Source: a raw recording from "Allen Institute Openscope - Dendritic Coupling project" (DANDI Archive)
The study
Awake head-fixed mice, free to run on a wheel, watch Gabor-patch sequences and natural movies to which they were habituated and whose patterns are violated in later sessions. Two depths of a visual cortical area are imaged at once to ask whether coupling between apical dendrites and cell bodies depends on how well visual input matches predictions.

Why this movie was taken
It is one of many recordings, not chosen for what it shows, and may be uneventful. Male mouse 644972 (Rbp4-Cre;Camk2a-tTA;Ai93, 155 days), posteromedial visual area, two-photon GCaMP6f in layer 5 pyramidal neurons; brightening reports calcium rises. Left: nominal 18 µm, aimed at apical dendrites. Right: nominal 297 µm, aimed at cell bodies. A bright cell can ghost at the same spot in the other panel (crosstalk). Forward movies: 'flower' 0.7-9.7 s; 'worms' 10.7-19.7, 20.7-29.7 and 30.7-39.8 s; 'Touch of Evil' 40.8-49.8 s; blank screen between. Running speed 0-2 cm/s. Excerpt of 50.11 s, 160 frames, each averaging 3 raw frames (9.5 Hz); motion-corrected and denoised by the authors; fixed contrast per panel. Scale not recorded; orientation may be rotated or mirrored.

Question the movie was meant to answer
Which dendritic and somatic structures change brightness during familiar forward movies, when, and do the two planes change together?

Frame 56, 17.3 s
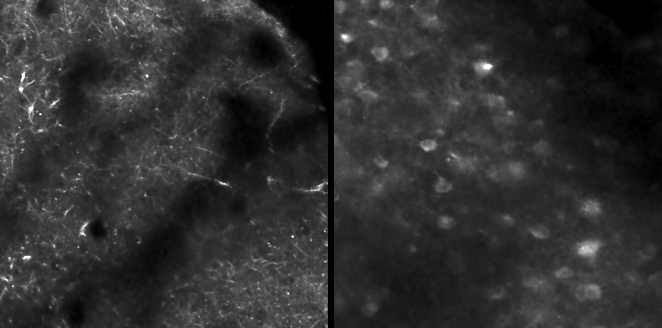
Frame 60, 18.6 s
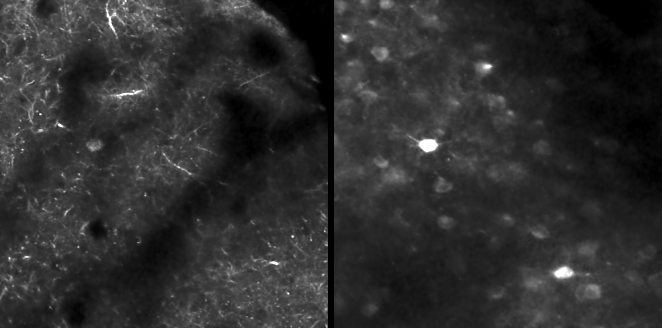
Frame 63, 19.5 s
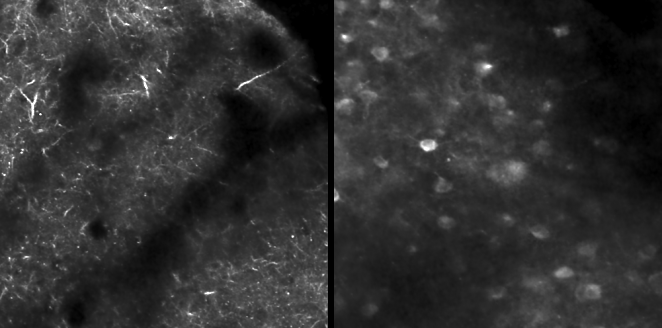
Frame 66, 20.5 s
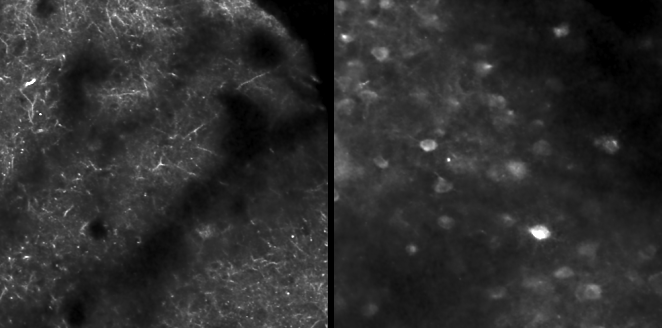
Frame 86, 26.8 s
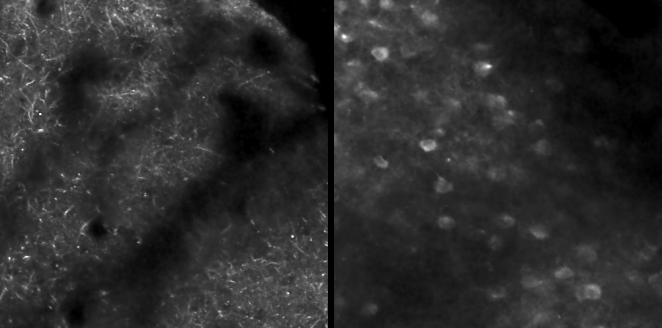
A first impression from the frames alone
Hidden recurrence about 6.5-8 s into all three 'worms' showings, within otherwise inconsistent sequences. Aligned to movie start, the compact soma rises at 17.3, 27.7 and 37.8-38.1 s, about 6.6, 7.0 and 7.1-7.4 s into the three showings. The lower-corner soma bursts with its nearly straight branch at 18.6 and 28.4-28.7 s, about 7.9 and 7.7-8.0 s into the first two. The notes compared mainly the 2.9 s mark and concluded that no sequence repeated. A narrow late epoch may therefore carry a weak, probabilistic visual drive. Against this, the compact soma also rises at 13.2, 25.2, 30.9 and 43.8 s, the lower-corner soma fires at 4.3 s in the third showing, and somata were also active about 6-7 s into the other two movies (7.6 and 47.0-47.9 s). An elapsed-time, rhythm or chance explanation is therefore open. The alignment was chosen after seeing the data.

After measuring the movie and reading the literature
Late movie recurrence looks like chance alignment
One cell fired late in all three showings of a film clip and another in two of three, but overlap like this is common by chance, and in two other recordings of the same mouse neither cell fired in that window in any of three further showings.

The test that would settle this, many 'worms' showings over full sessions, could not be run. The tests that could be run came out against a hidden late response to the clip.

What is seen is real calcium activity. The image is still (at most 0.5 px) and the named transients are more than twenty times frame noise. The compact soma rises 6.6, 6.7 and 7.4 s into 3 of 3 showings; the lower-corner soma peaks at 7.9 and 8.0 s in 2 of 3, and at 4.3 s in the third. The mid-top dendrites are active late in 2 of 3. The compact soma fires six large events across worms, three of them outside the window.

Chance readily gives this. Shuffling within showings gives an equally tight triple 19% of the time. The lower soma's pair has p=0.056 before allowing for its selection from 59 ROIs. Five of 59 ROIs show a tight pair against 2.8 expected. Reliability between showings is nil (-0.04, p=0.88). The method detects synthetic locked responses in 30% of cells in 83% of runs but in 10% of cells only 43%, so a few-cell effect could hide.

The most telling test uses the same field, with the same cells identified by local matching, the day before and a week later. In the first reader's own 6.5-8.2 s window, the compact soma fired in 0 of 3 further forward worms showings and 2 of 7 others; the lower soma in none of 10. Against my reading, a window of 6.3-7.9 s, chosen after I had seen the traces, gives 4 of 6 worms showings (p=0.029), but three of those hits defined the effect and the fourth vanishes with onset timing. Worms-to-worms population correlation the day before was 0.25 (p=0.04 uncorrected), so some movie drive there is possible. Silence on other days could also reflect drift or depth.

Elapsed time is not supported (10 s locking R=0.07). Frame averaging limits timing to 0.3 s, and denoising would not create a recurrence; choosing this excerpt and this alignment could.

One relation holds without the movie clock: the straight branch rises with the lower soma in 3 of 3 bursts, and that soma is clearly its best match of 59 (r=0.83, next 0.23). That they are one cell is inferred, not traced. Mid-top's link to the compact soma is not specific (0.66 against 0.62). Tight soma-tuft coupling is known in V1 layer 5 (PMC6974354), and sparse, variable movie episodes in V1 (PMC8397750). No report of this recurrence was found. Cause, state and scene content remain untested. I judge it a post hoc chance alignment, about 85%, for these two somata in this mouse only.

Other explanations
(a) Weak probabilistic drive by a late 'worms' scene, about 8%. For: compact 3 of 3 and lower 2 of 3 showings in this clip. Against: 0 of 3 held-out showings for both; 3 of 6 compact worms events lie off-window; no population reliability.
(b) Elapsed time or end-of-movie expectation, about 4%. For: compact soma fires at flower+6.8 and +6.6 s the day before. Against: held-out clips 2 of 10 showings in window, p=0.55; 10 s phase locking R=0.07, p about 0.91; all-showing test p=0.076 even with the defining events and a post hoc window.
(c) Intrinsic rhythm or slow state, about 3%. For: the compact soma fires in bouts. Against: 5 s R=0.30, p=0.19; 3.3 s R=0.25, p=0.29. Pupil, eye position and fine running data are not available, so state is untested.
(d) Motion, focus, crosstalk or processing: displacement at most 0.5 px. A core-soma ghost is visible at x94,y145 at 18.6 s, but the branch is not at the lower soma's mirror position. Authors' denoising and 3-frame averaging can smooth timing but would not place events seconds apart at a fixed movie phase. Excerpting matters more: this 50 s was one of many possible.
(e) Running 0-2 cm/s in 2.5 s bins: no clear relation by inspection, too coarse to exclude.

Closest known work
Nearest: PMC8397750 (opened, passages). V1 excitatory neurons respond to repeated natural movies in brief episodes, precise in time, variable in gain across trials and weeks. Same: sparse episodes with failures are the form a true effect would take. Differs: V1, many trials, time-locked; here two somata, three showings, no locking above chance. Nothing new is left over.
PMC10619982 (opened, passages): 97% of AM-PM broad-spiking units movie-tuned, mean 6.3 fields per cell; it quotes about 40% for earlier calcium data. So true tuning in PM would be unsurprising. Differs: electrophysiology, many repeats.
PMC6974354 (opened, passages): V1 layer 5 tuft events are nearly all seen in the soma, about 40% of somatic events attenuate towards the tuft. Similar: branch with lower soma 3 of 3; mid-top strong in 4 of 7 compact events. Differs: V1, GCaMP6s, traced cells; here membership is inferred and, for mid-top, not specific.
PMC8397766 (not opened, abstract): natural-movie responses in V1 drift across sessions, which limits what absence on other days can refute.
PMC6948932 was not in the open collection.

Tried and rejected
Motion, duplicated frames, bleaching. Population and per-cell reliability, pair/triple shuffles, windowed population activity, synthetic control. Compact-soma locking to 10, 5, 3.3 s. Held-out windows with peak and onset timing and two windows; leave-one-out dendrite ROIs and specificity.
Measurements not followed up: flower-Touch of Evil correlation in the main clip 0.31, 0.20 after slow-trend removal, not among pairs at p<=0.05; main worms-flower 0.14 and Touch of Evil-worms 0.07, both p=0.04 uncorrected, are different-movie pairs; other-mouse flower-flower 0.22 (p=0.03) is matched by different movies (mean 0.26); second other mouse flower-flower 0.06 (p=0.04) and worms-flower 0.095 (p=0.04), uncorrected. 
Corrected from my first draft: the held-out window was not fixed in advance (6.3-7.9 s was post hoc); the 6.5-8.2 s result replaces it. The mid-top-to-compact pairing is narrowed as non-specific.

